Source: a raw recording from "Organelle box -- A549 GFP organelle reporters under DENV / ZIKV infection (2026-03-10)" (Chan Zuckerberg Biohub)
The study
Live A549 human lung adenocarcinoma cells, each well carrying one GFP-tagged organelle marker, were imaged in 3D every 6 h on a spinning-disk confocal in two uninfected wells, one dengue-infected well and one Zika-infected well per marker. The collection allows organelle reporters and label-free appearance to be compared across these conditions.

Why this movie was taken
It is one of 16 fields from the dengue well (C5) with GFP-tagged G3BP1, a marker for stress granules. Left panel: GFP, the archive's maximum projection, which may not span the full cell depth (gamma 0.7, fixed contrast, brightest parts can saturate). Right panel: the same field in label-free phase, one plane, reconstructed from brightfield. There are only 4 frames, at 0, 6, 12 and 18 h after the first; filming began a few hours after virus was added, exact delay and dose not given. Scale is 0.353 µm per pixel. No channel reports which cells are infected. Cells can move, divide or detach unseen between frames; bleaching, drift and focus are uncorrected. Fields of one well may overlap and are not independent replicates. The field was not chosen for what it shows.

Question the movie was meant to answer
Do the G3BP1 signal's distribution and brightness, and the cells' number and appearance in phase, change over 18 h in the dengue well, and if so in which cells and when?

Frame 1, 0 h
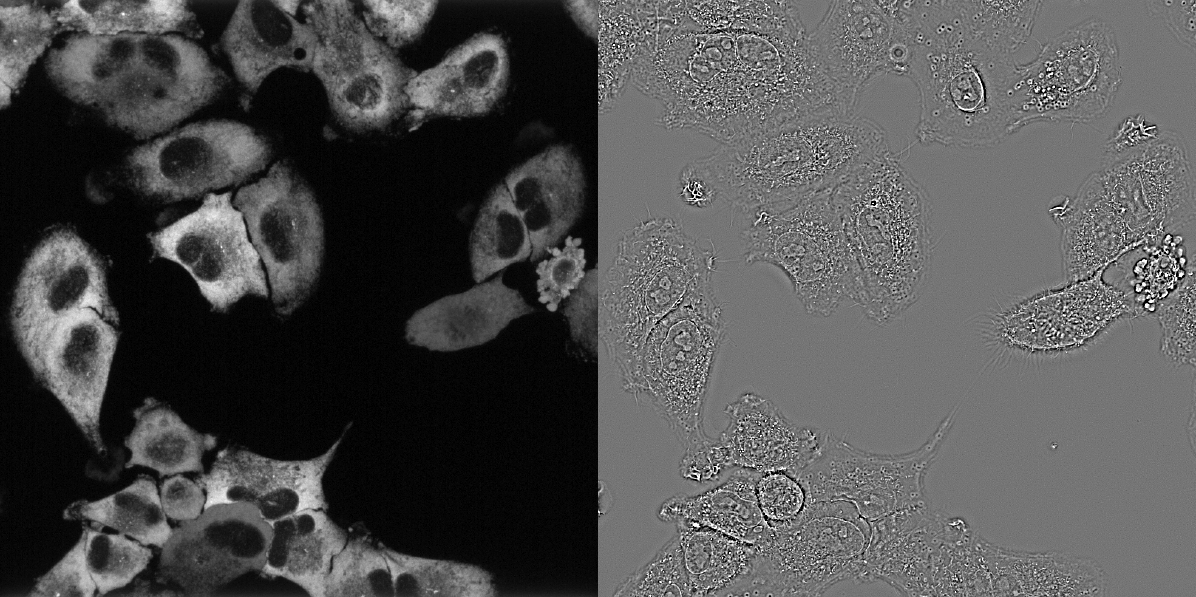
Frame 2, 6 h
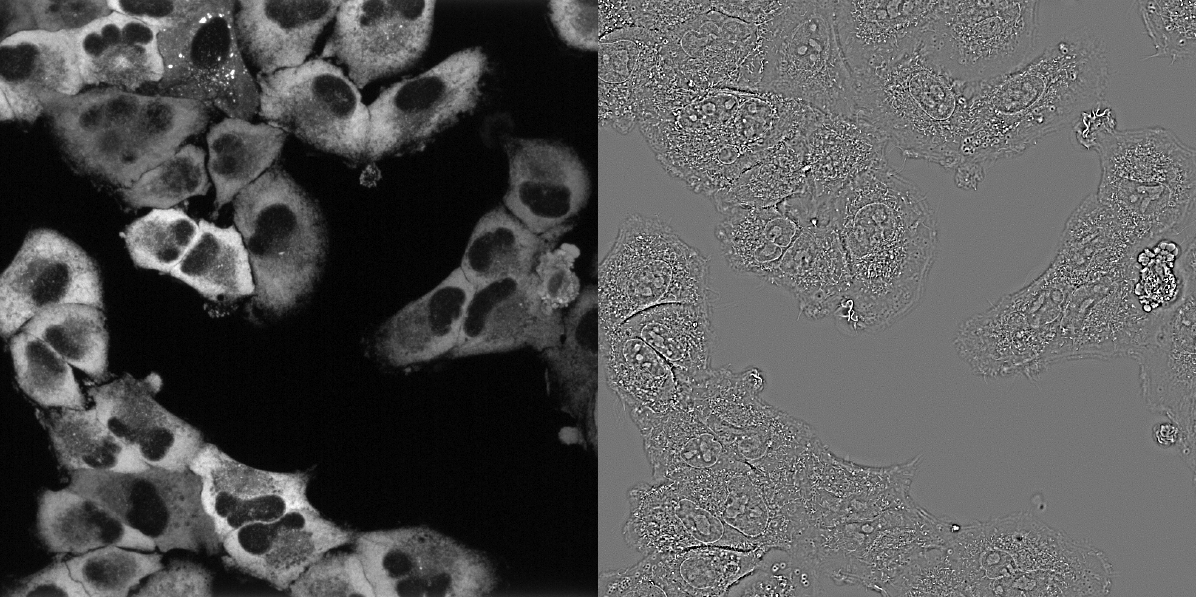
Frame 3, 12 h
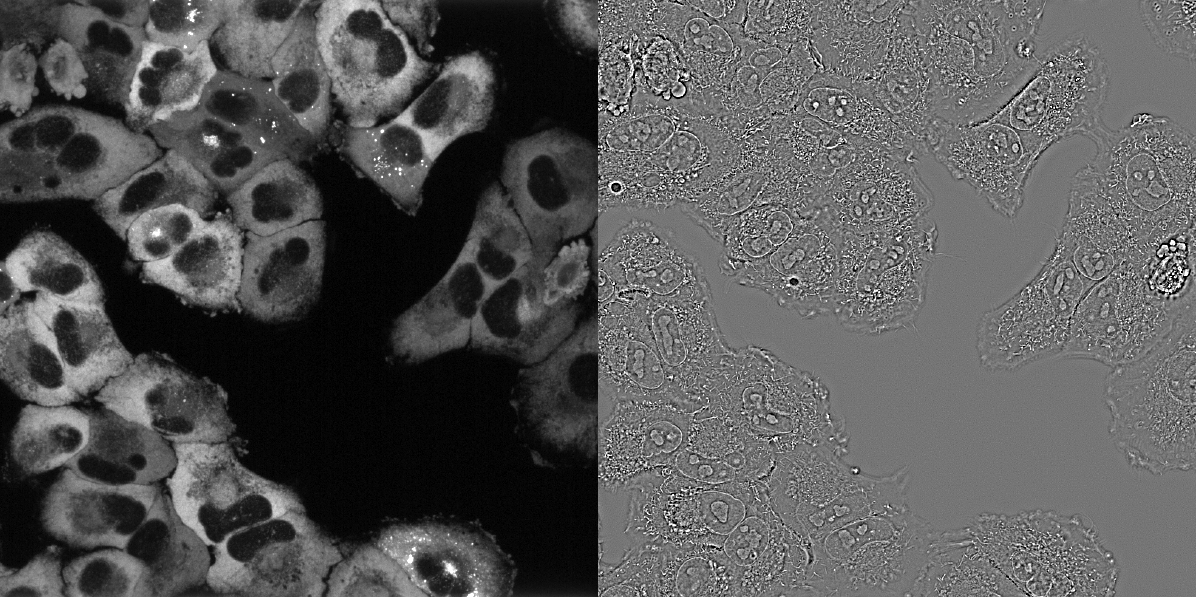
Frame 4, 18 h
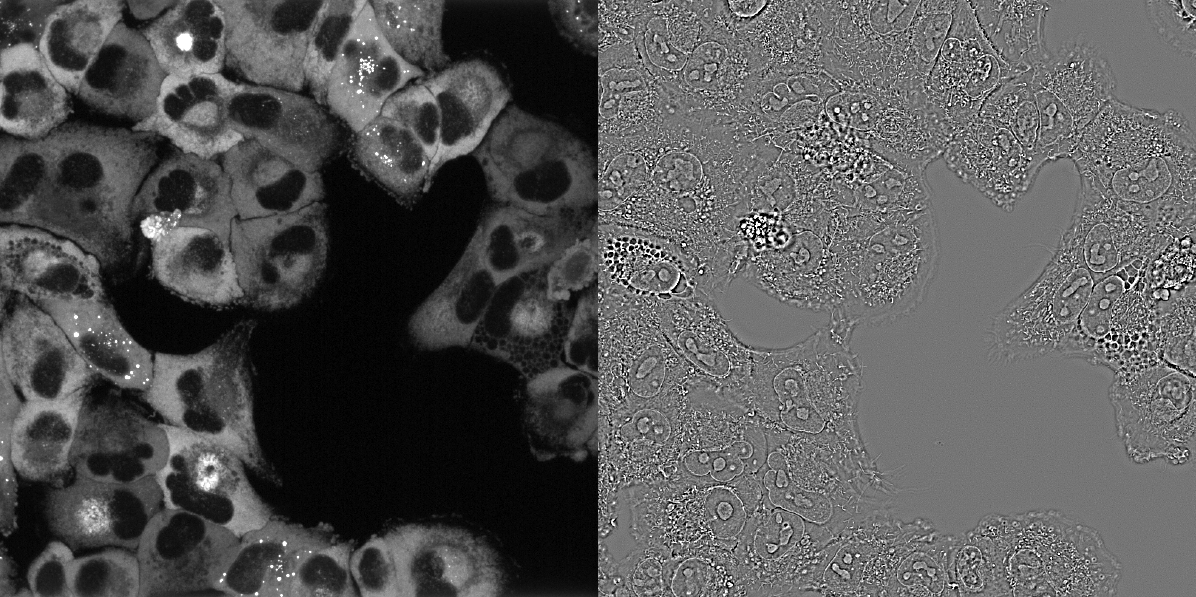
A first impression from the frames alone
Both vacuolated cells also carry a smooth juxtanuclear G3BP1 patch and lack scattered puncta. Seen: at 18 h both cells filled with G3BP1-excluding vacuoles have a bright, hazy G3BP1 patch beside the nucleus. In the right-hand cell a patch was present at 12 h, before vacuoles were evident. The rosette cell also has some small dark holes near its rosette. The elongated cell next to the left vacuolated cell instead has many round puncta in a smooth, vacuole-free cytosol. Inference: there may be two response routes, one of dispersed stress granules and one of juxtanuclear recruitment followed by vacuolation, possibly reflecting different stages or strengths of viral translation and membrane remodelling. Two vacuolated cells are too few to establish the link.

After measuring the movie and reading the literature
Vacuole-filled dengue-well cells: G3BP1 patches, sometimes puncta too
In the dengue well, five of six clearly framed cells that filled with bubbles also gathered the stress-granule protein G3BP1 beside the nucleus, but two of the six also had scattered granules, so the proposed split into two separate routes is not supported; whether patch and bubbles are linked was not tested.

What is missing comes first: cells were hand-picked, no blind scoring or co-occurrence test was made, nothing stains virus or ER, and the patch-first order fails in most cells that could test it.

Two cells in this dengue-well field fill with G3BP1-excluding vacuoles by 18 h, visible in both GFP and phase. Both have a smooth juxtanuclear patch (contrast 1.68 and 1.70) and 1 and 0 puncta, against 15 in the elongated neighbour. At a looser threshold the left cell scores 10. Its patch is also only 1.17 times its brightest cytosol, so projection or displaced cytosol could explain much of it. The right cell is stronger: its patch is 2.5 times cytosol at 12 h, before vacuoles are evident, so vacuoles cannot have made it by displacement.

Across four dengue fields I scored six well-framed vacuolated cells. Five have a patch or compact cluster at 18 h; two have many puncta (26 and 16), at every threshold tried. The 'no puncta' rule therefore fails. In DENV_10 the left-edge cell has vacuoles, a smooth patch and one punctum at 12 h, then a cluster and 26 puncta at 18 h. This suggests stages rather than separate routes, but it is one cell whose identity over six hours is inferred. Of five cells without evident vacuoles at 12 h, only the main right cell had a patch above cut-off; the others measured 1.28, 1.36, 1.0 and 0.89. Patch before vacuoles is thus one observed case, not a rule. Four other cells have patches or rosettes without extensive vacuoles, so a specific link is unproven.

Bright-region totals at 18 h are 12-15 in the dengue fields, 4 in the uninfected field and 8 in the Zika field. They include cell rims and puncta, and rest on one well each. In the control field, by eye, the juxtanuclear zone is dim with small dots and no broad patch.

A plausible meaning is that G3BP1 gathers at perinuclear sites rich in viral RNA while the ER later dilates. That is untested here. The nearest paper opened shows G3BP1 colocalising with dengue RNA in fixed cells; others report it with Zika dsRNA, delayed dengue stress granules and Zika ER-derived vacuoles. Left as new is the live same-cell combination. The maximum projection, 6 h spacing and single phase plane limit every claim. Blind scoring of all dengue, Zika and control fields, with dsRNA and ER labels, would decide it.

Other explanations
(1) Two separate routes (10%). FOR: 4 of 6 vacuolated cells have 0-1 puncta at 0.12; neighbour has puncta without vacuoles. AGAINST: 2 of 6 have both; one seems to go from patch to puncta. (2) Projection/displacement, patch being thicker or vacuole-free cytosol (20%). FOR: left 1.17x its best cytosol, DENV_10 lower-left 1.68x, middle contrast only 1.54. AGAINST: right cell 2.5x before vacuoles. It remains possible for weaker patches. (3) Centrosomal/aggresome gathering or stress in GFP-G3BP1 cells, independent of viral RNA (20%). FOR: small juxtanuclear dots in control cells. AGAINST: no broad smooth patch seen in one control field. (4) Two independent common late features, co-occurring by chance: not tested; patches without extensive vacuoles are also present (four measured cells, contrast 1.83-2.12, one with a few holes), so a specific link is unproven. Rivals 3 and 4 can overlap with the main explanation.

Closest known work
Nearest opened: PMC4081823 (passages read): G3BP1 colocalises with dengue-2 RNA in fixed Huh-7 cells, including punctate patterns; no live sequence or vacuole link in the passages. PMC6613768 (passages read): in Zika-infected Huh7, G3BP1 goes from diffuse to colocalised with dsRNA; other virus, fixed. PMC11962251 (review, passages read): DENV induces delayed stress granules, citing Xia 2015, titled for G3BP1 granules in human lung epithelial cells (not opened). PMC6971992 (review, passages read): Zika causes ER-derived vacuoles and paraptosis-like death, citing Monel 2017 (not opened). PMC8121593 (abstract only): dengue exposure vacuolates monocytes. Left as new: live, same-cell sight of a juxtanuclear G3BP1 patch with vacuoles in a dengue well, 5 of 6 hand-picked cells; not found in the open literature searched.

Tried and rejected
Patch counter against local cytoplasm reference: non-discriminating. First version printed nothing. Phase vacuole clusters: found main R, missed DENV_10 cells, so its zeros for controls are not evidence. Masked contrast: recovers all nine known patches above 1.5, but also outlines bright cell rims and puncta; used for named cells and, with that warning, field totals. My first draft said the patch appears to precede vacuoles in DENV_10 lower-left; at 1.36 it is below cut-off, so that is withdrawn. It also suggested Zika vacuoles lack the patch; narrowed to an unmeasured impression.

